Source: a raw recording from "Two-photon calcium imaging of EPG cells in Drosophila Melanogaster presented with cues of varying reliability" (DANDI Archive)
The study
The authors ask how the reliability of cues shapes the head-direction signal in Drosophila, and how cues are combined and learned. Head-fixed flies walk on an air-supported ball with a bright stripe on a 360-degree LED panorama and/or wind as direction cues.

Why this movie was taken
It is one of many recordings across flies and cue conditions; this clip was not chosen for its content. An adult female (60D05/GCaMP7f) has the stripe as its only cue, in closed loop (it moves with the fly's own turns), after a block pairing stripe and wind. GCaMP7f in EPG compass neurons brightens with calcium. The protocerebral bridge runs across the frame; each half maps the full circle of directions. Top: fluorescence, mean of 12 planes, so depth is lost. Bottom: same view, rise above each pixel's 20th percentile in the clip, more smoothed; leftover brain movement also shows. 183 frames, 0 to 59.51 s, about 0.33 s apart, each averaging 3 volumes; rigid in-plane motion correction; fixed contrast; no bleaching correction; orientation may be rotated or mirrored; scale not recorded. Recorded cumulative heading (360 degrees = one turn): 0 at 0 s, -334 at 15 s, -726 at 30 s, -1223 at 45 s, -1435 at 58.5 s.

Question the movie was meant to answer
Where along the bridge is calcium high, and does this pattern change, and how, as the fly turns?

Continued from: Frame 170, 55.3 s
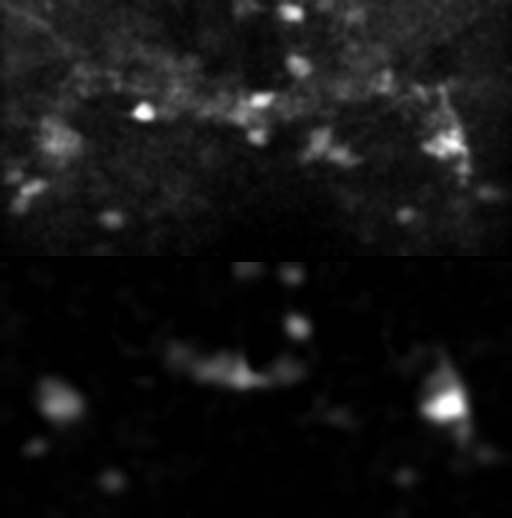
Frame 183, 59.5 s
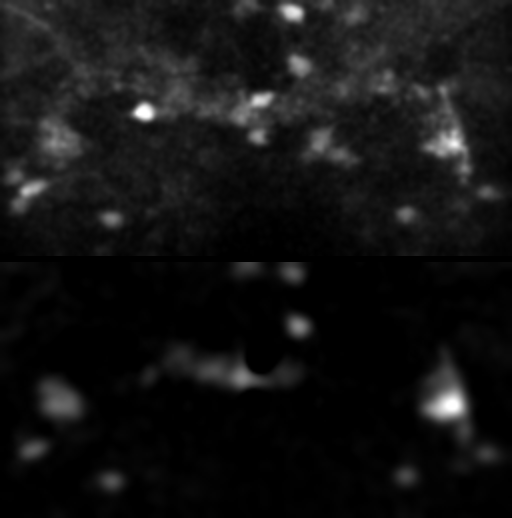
The EPG bump now stays at the seam of the linear map for about 4 s, rocking rather than advancing, and this time the fly is hardly turning either. By 58.2-58.9 s both copies lean back: the leading outer end of one half and the innermost glomeruli of the other dim as trailing middle glomeruli re-light. They largely recover by 59.5 s. The lean follows a real counterturn: heading goes back 34 degrees between 57.0 and 58.5 s, and the bump retreats about 40 degrees, so here the compass follows a small turn closely, as PEN input and the stripe would both make it do.

Heading at 58.5 s is 1435 degrees, 5 short of four turns, and the bump is within about half a glomerulus of its starting offset after four laps. Errors that built up within laps therefore did not accumulate. PEN integration alone would probably carry such errors forward, so the stripe probably keeps correcting the bump, although chance compensating drift cannot be excluded.

Unlike the stalls near 16-19 and 32-34 s, this stay needs no opposing input, because net turning is small. A spot below the dimming outer end keeps its rise, fitting slower somatic calcium or slightly different tuning.

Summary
The EPG neurons hold one head direction as an activity bump. Known wiring writes it once in each half of the bridge, recurrent excitation and inhibition sustain it, PEN turning signals shift it, and plastic inhibitory visual inputs tie it to the stripe. GCaMP7f shows the paired copies making about four laps in one direction, about 1480 degrees by 59.5 s, against 1435 degrees of turning by 58.5 s. The bump is usually within 60 degrees of heading, but does not move evenly with it. It stalls at the seam of the linear map near 16-19 and 32-34 s while the fly turns about 115 degrees each time, then catches up. Near 40-41 s it slips back about two glomeruli, broad and dim, as the fly turns on; it stays roughly 60-100 degrees behind until 44 s and makes up most of this by 45-46 s. Small retreats shared by both halves are frequent, but only those at 8.8 and 58.5 s match a counterturn in the recorded heading. The stripe probably keeps correcting the bump, but this movie cannot separate stripe input from PEN input.

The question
The movie answers the question clearly for the pattern and largely for its relation to heading. EPG calcium is high at one moving location per half. Away from the seam this gives a single copy in each half (5.9, 20.6, 35.6 s); at the seam both ends of each half are active (16.3, 31.7, 44.8 s). Both copies slide in the same direction along the bridge, leaving one end and reappearing at the other. Four laps for four turns show that the bump follows heading without accumulating error, while within each turn the offset swings by a glomerulus or more. Heading is recorded only every 1.5 s, so turns briefer than that cannot be matched to small bump movements.

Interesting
1. On all four laps the bump leaves the seam when heading is about 140-170 degrees past a whole turn (near 4.3, 19.6, 34.7 and 45.4 s), although it arrives at varied headings. Stripe position may release it, with ring-neuron input holding the seam wedges until then. I am fairly sure of the timing, less of the cause. In a wind-cued recording of the same fly, one fast crossing of the seam kept pace with turning (about 165 degrees in 3 s), which argues against a network that always sticks there; one crossing is little evidence. Rotate the stripe and ask whether the stall moves to other glomeruli.

2. The slip at 40-44 s is the largest mismatch. Activity halves in brightness and spreads while the fly turns at 25-55 degrees per second, then the bump leaps about 80-100 degrees in 1 s around 44.1-45.1 s. This could be conflict between PEN drive and stripe input, resolved by the stripe. I am moderately sure of the slip, less of its cause. Repeat with the stripe off or PEN neurons silenced, with finer heading samples.

3. Spots outside the bridge light up at the same bump position on each lap, and the pair beneath it stays bright during brief retreats. They are probably direction-tuned EPG cell bodies. Slower somatic calcium could explain the persistence, but so could belonging to the neighbouring, still active glomerulus. I am fairly sure of the tuning, less of identity or kinetics. Trace them through separate planes, label single cells and compare decay rates with their glomeruli.

